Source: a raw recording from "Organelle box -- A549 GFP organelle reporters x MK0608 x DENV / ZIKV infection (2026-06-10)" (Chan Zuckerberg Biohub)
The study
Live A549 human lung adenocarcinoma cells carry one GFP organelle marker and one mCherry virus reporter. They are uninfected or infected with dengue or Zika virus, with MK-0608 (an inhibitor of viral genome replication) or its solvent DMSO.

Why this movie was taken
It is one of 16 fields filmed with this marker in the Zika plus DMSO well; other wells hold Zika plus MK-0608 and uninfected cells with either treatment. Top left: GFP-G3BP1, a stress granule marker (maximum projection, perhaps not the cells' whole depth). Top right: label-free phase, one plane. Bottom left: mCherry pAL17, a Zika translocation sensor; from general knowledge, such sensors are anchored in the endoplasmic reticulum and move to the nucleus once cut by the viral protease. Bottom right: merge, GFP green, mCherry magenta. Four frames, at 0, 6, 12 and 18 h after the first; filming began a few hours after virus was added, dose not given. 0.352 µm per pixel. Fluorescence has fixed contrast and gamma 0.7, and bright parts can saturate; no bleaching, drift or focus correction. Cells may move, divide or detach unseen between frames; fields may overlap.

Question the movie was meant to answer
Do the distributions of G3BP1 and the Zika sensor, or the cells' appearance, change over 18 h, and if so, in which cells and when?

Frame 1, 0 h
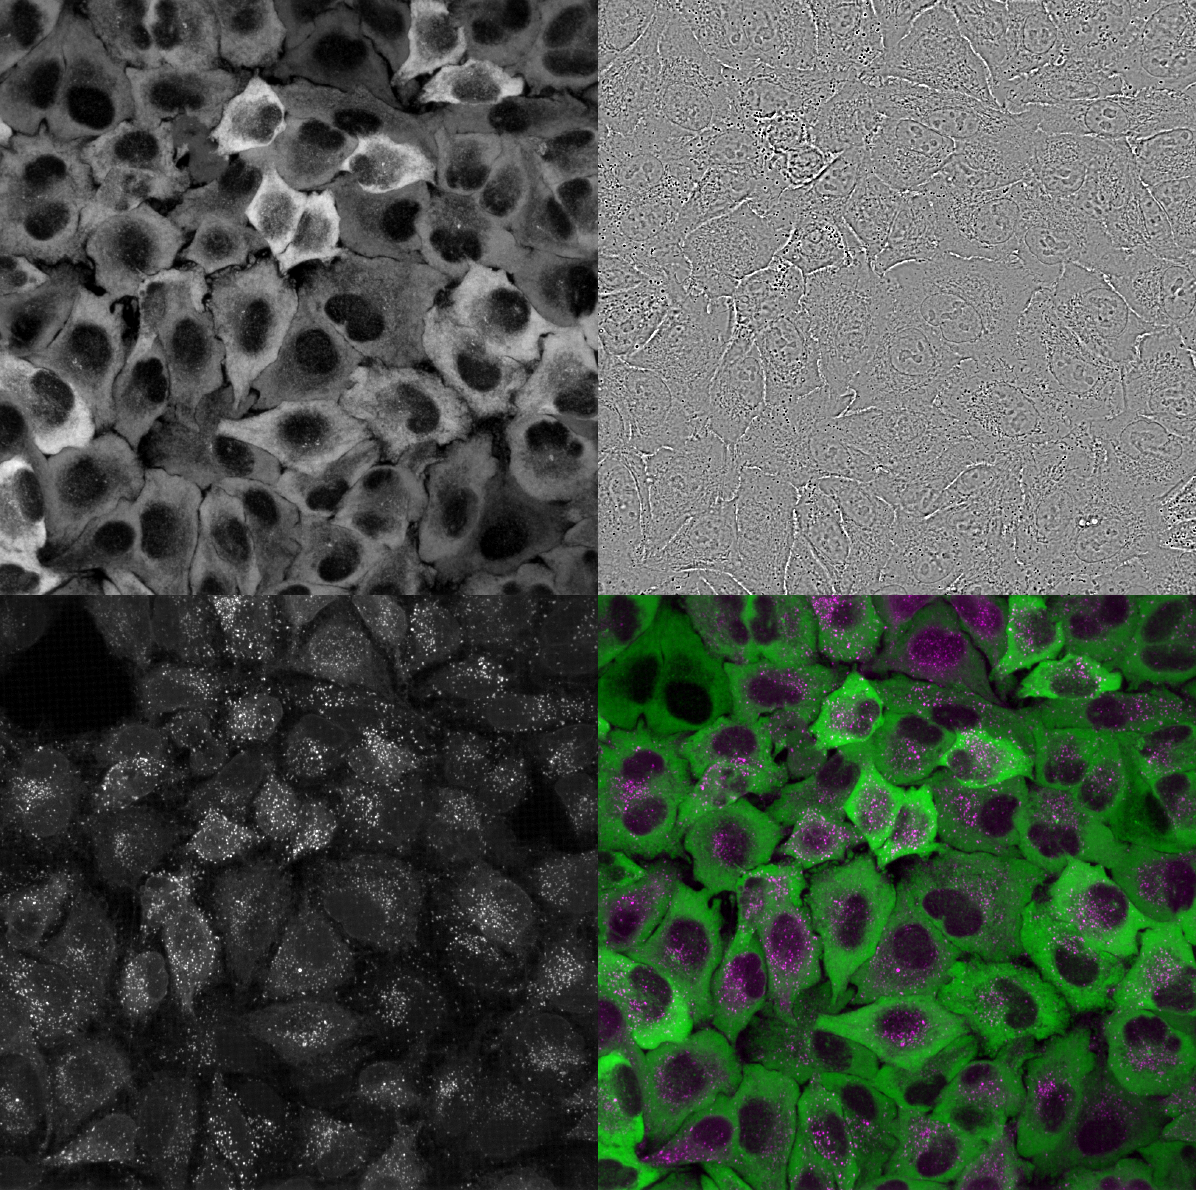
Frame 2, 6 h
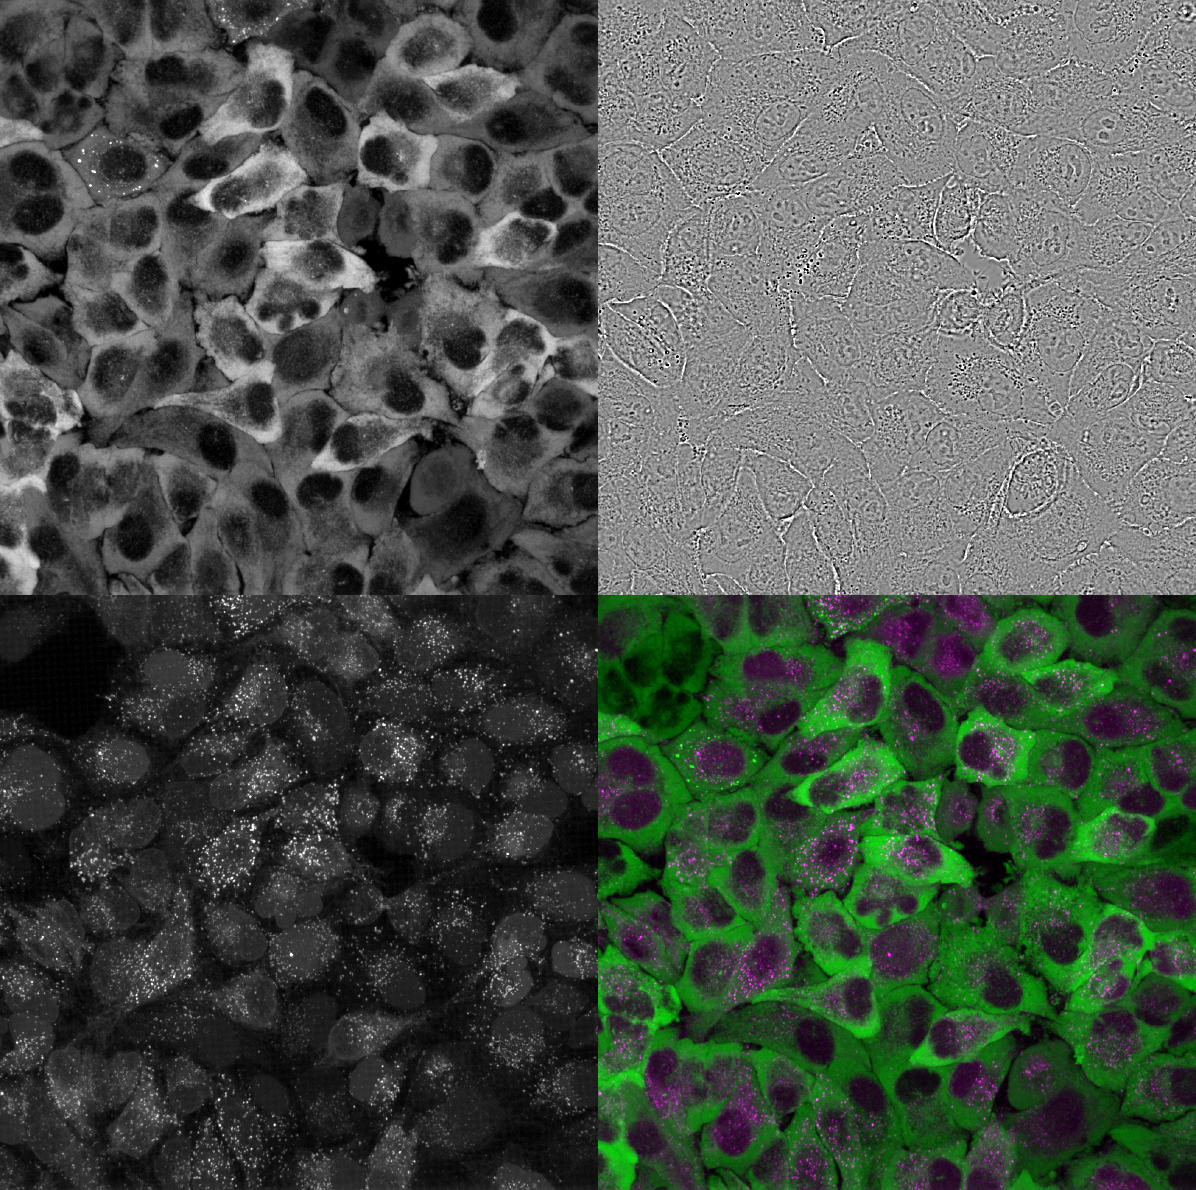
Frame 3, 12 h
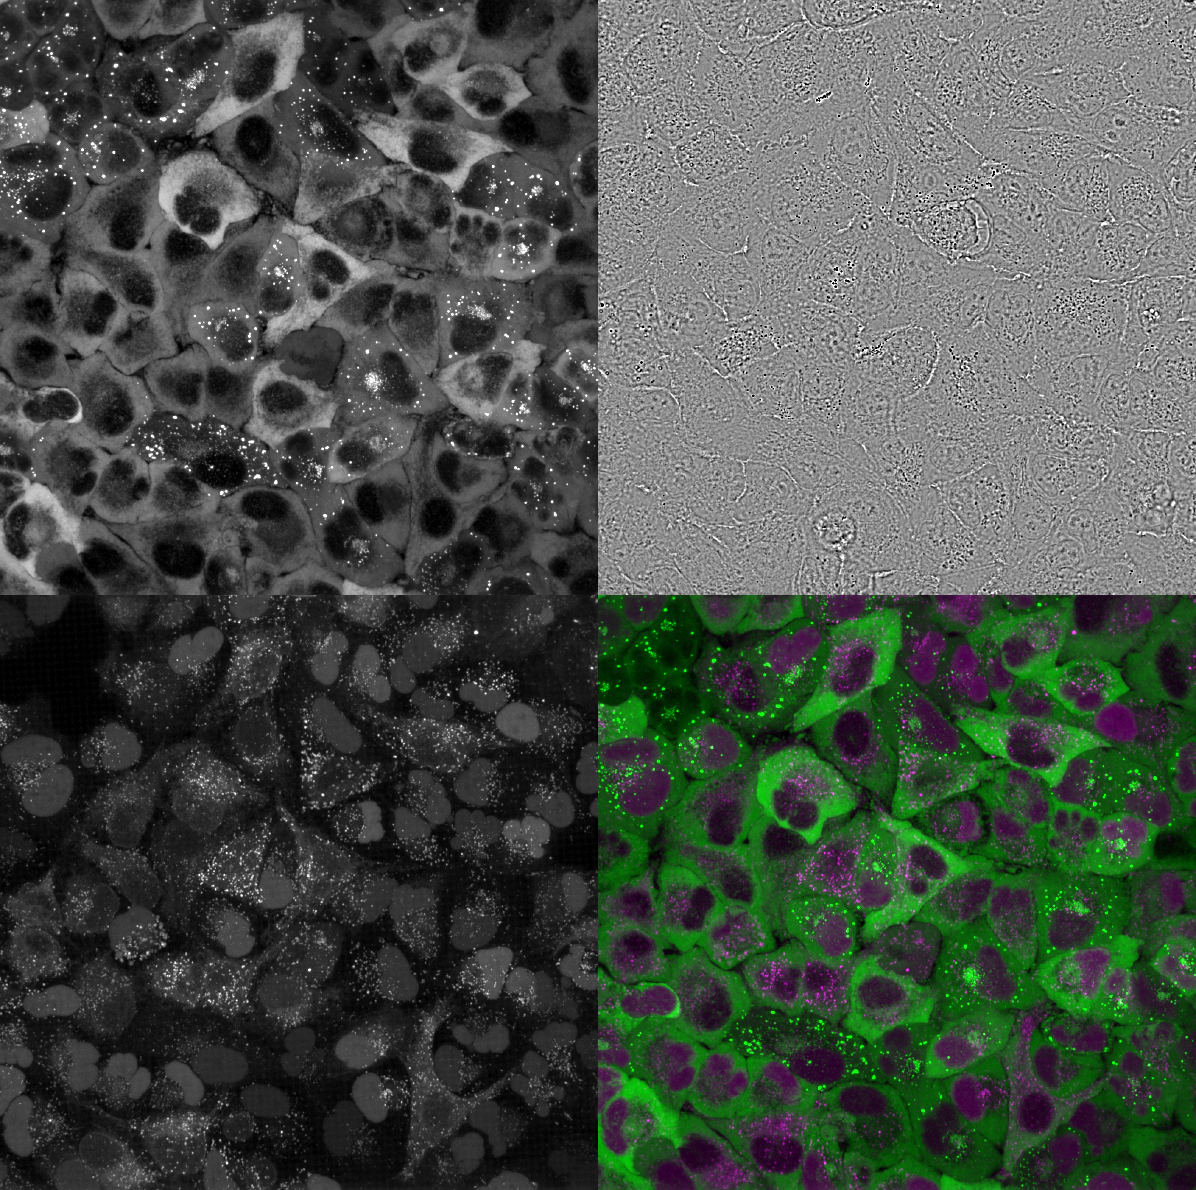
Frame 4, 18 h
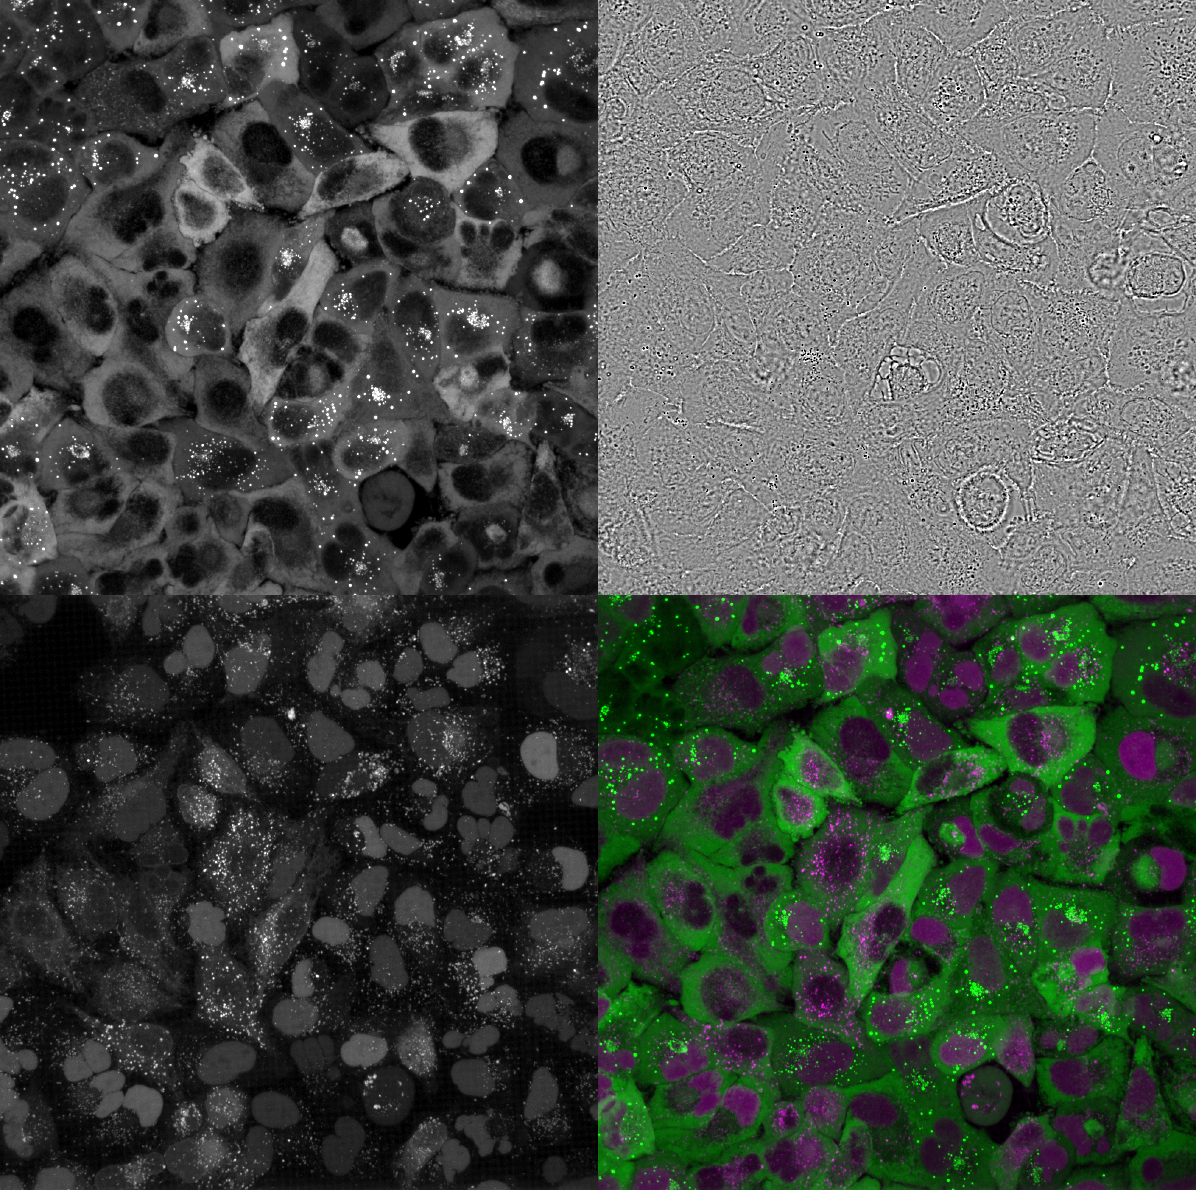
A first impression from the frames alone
A rounded cell pair becomes a nested, ring-bounded body whose core shrinks: entosis-like engulfment rather than a viral ER compartment?. Seen: at 6 h two adjacent rounded cells with smooth, dim G3BP1 border a new gap. At 12 h one of those positions holds a concentric G3BP1 structure with a phase ring and vacuoles beside a crescent nucleus. At 18 h a small, bright G3BP1 core lies inside a dark, G3BP1-free ring. Rounded body, then concentric body, then condensed core in a clear space looks like an inner cell being enclosed and shrinking. Known: rounded or mitotic epithelial cells can be taken into neighbours, and a large vacuole bends the host nucleus into a crescent. Inference: some 'bent nucleus plus mass' cells, usually credited to Zika ER remodelling, may be cell-in-cell structures, perhaps of infected cells. A dark gap around the core fits a vacuole better than ER continuous with the cytoplasm. Six-hour gaps make identity across frames positional only.

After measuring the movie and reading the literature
Nested bodies are probably Zika compartments, not swallowed cells
In Zika-infected lung cells, 11 of 11 bright "cores" examined sat beside a nucleus and held no visible nucleus of their own, so they are more likely virus-induced compartments inside one cell than swallowed cells, although this was not tested with membrane, DNA or viral labels.

What cannot be tested comes first: no ER, viral, membrane or DNA label, no z-stack, and 6 h gaps. Neither a viral compartment nor an engulfed cell can be proved here.

The pictures described are there: rounded dim cells at 6 h, a concentric body with a crescent nucleus at 12 h, and a bright core in a dark zone at 18 h. The sequence joining them is not. At 12 h both upper positions hold cells side by side, each with sensor-positive nuclei. The gap has two rounded pairs where two large cells lay at 0 h, which suggests recent division. The two phase rings belong to different bodies.

Shrinkage is not supported. Away from the nucleus the core radius measures 1.4 µm at 12 h and 4.2 µm at 18 h, with peak G3BP1 rising from 167 to 374. An all-angle measure gives only 2.8 µm at 18 h, and a broad body at 12 h might have condensed, so I claim brightening in one positional match, not growth. The dark zone, 61-66 units, is brighter than the nucleus (36), so it is not shown to be empty, though projected haze could contribute.

The form recurs. Among the top detections at 18 h, 11 of 24 Zika+DMSO tiles (9 clear, 2 partial) and 0 of 24 control tiles were core bodies; 8 of 16 without the main movie. All infected fields come from one well, and granules weaken the blinding. In 11 of 11 the core had one nuclear segment close by, less sensor than that nucleus, and no visible nuclear hole. Exceptions: 2 of 11 nuclei were not above the field's median sensor level, and 4 of 11 were not less solid than the median nucleus, so the bend is not universal.

Known biology fits. Zika replication vesicles cluster on one side of the nucleus in about 80% of infected A549 cells by 24 h (PMC13288479), and G3BP1 colocalises with Zika replication sites in Huh7 (PMC6613768). I commit to a G3BP1-containing replication compartment at about 80%, for these 11 bodies only. A dying cell state may coexist.

Maximum projection could create overlap or hide a membrane; averaging did affect the radius, as stated. One loose end, the body at x416,y210 at 18 h, has two nuclear lobes beside a separate curved nucleus and could be a true cell-in-cell (about 25%), but its rim is incomplete. The record has no paper and reports none of this.

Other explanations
1. Entosis giving the named core (about 5%). For: crescent nucleus, phase ring, rounded cells nearby; mitotic entosis is known. Against: both cells persist side by side at 12 h; no nuclear hole or nuclear sensor signal in 11 of 11 cores; infected-only repeat. Not excluded: an inner cell whose nucleus is already digested, or that lacks sensor.
2. Dying or condensing infected cell with a retained core (about 12%; can coexist with the best explanation). For: very dim cytoplasm, phase rings and vacuoles at 18 h. Against: sharp nuclear sensor signal.
3. Projection overlap (about 3% for the core). GFP is a maximum projection; an overlying bright structure could look like a core, but the repeated position beside the nucleus argues against chance overlap.
4. Body at x416,y210, 18 h: dim round body with two sensor lobes, separate curved nucleus, phase ring. One body of its kind noted. True cell-in-cell about 25%; otherwise a rounded cell over or against its neighbour, or a multinucleate cell. Its bright rim (about 200-400 against 40-140 inside) is missing at the lower right, so enclosure is not shown.

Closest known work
Nearest: PMC13288479 (opened in passages): Zika replication vesicles cluster on one side of the nucleus in about 80% of infected A549 cells by 24 h, in a vimentin cage at the microtubule-organising centre. Same virus, cell line and geometry; differs: fixed cells, and the passages show G3BP1 as stress granules in West Nile infection, not as this core.
PMC6613768 (opened): G3BP1 colocalises with Zika dsRNA/NS5 and is in isolated replication complexes; fixed Huh7.
PMC10754076 (opened): live Zika ER clusters converge into a perinuclear compartment; no G3BP1.
PMC13517270 (opened) and PMC8699624 (abstract only): large toroidal Zika compartment by the nucleus.
PMC10907354 (opened): entosis review; crescent host nucleus, vacuole, mitotic entosis. No virus case in the passages read.
PMC10830107 (opened): G3BP1 and Zika RNA condensation.
What is left: solid G3BP1 cores with dimmed cytoplasm in live A549, 11 bodies; a detail of a known compartment. Searches for Zika with cell-in-cell returned no report; limited search.

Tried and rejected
The ring-contrast detector is not specific: it also picks wedges between cells and granule clusters (18 h scores above 3: 7, 10, 6 in Zika+DMSO; 2 in Zika+MK; 0 and 2 in uninfected), so tiles were judged by eye, and it was designed after seeing the main example. Core growth in other cells could not be measured: fixed positions at 12 h often miss the shifted cell. My first claim that the core grows was narrowed to 'shrinkage not supported'. Averaging over all angles mixes nucleus and cytoplasm. Otsu segmentation merged neighbouring nuclei in a check. Nucleus masking failed in checks. In the main movie the cores are unsaturated; one core in another movie (tile 24) reaches 1000, the ceiling.

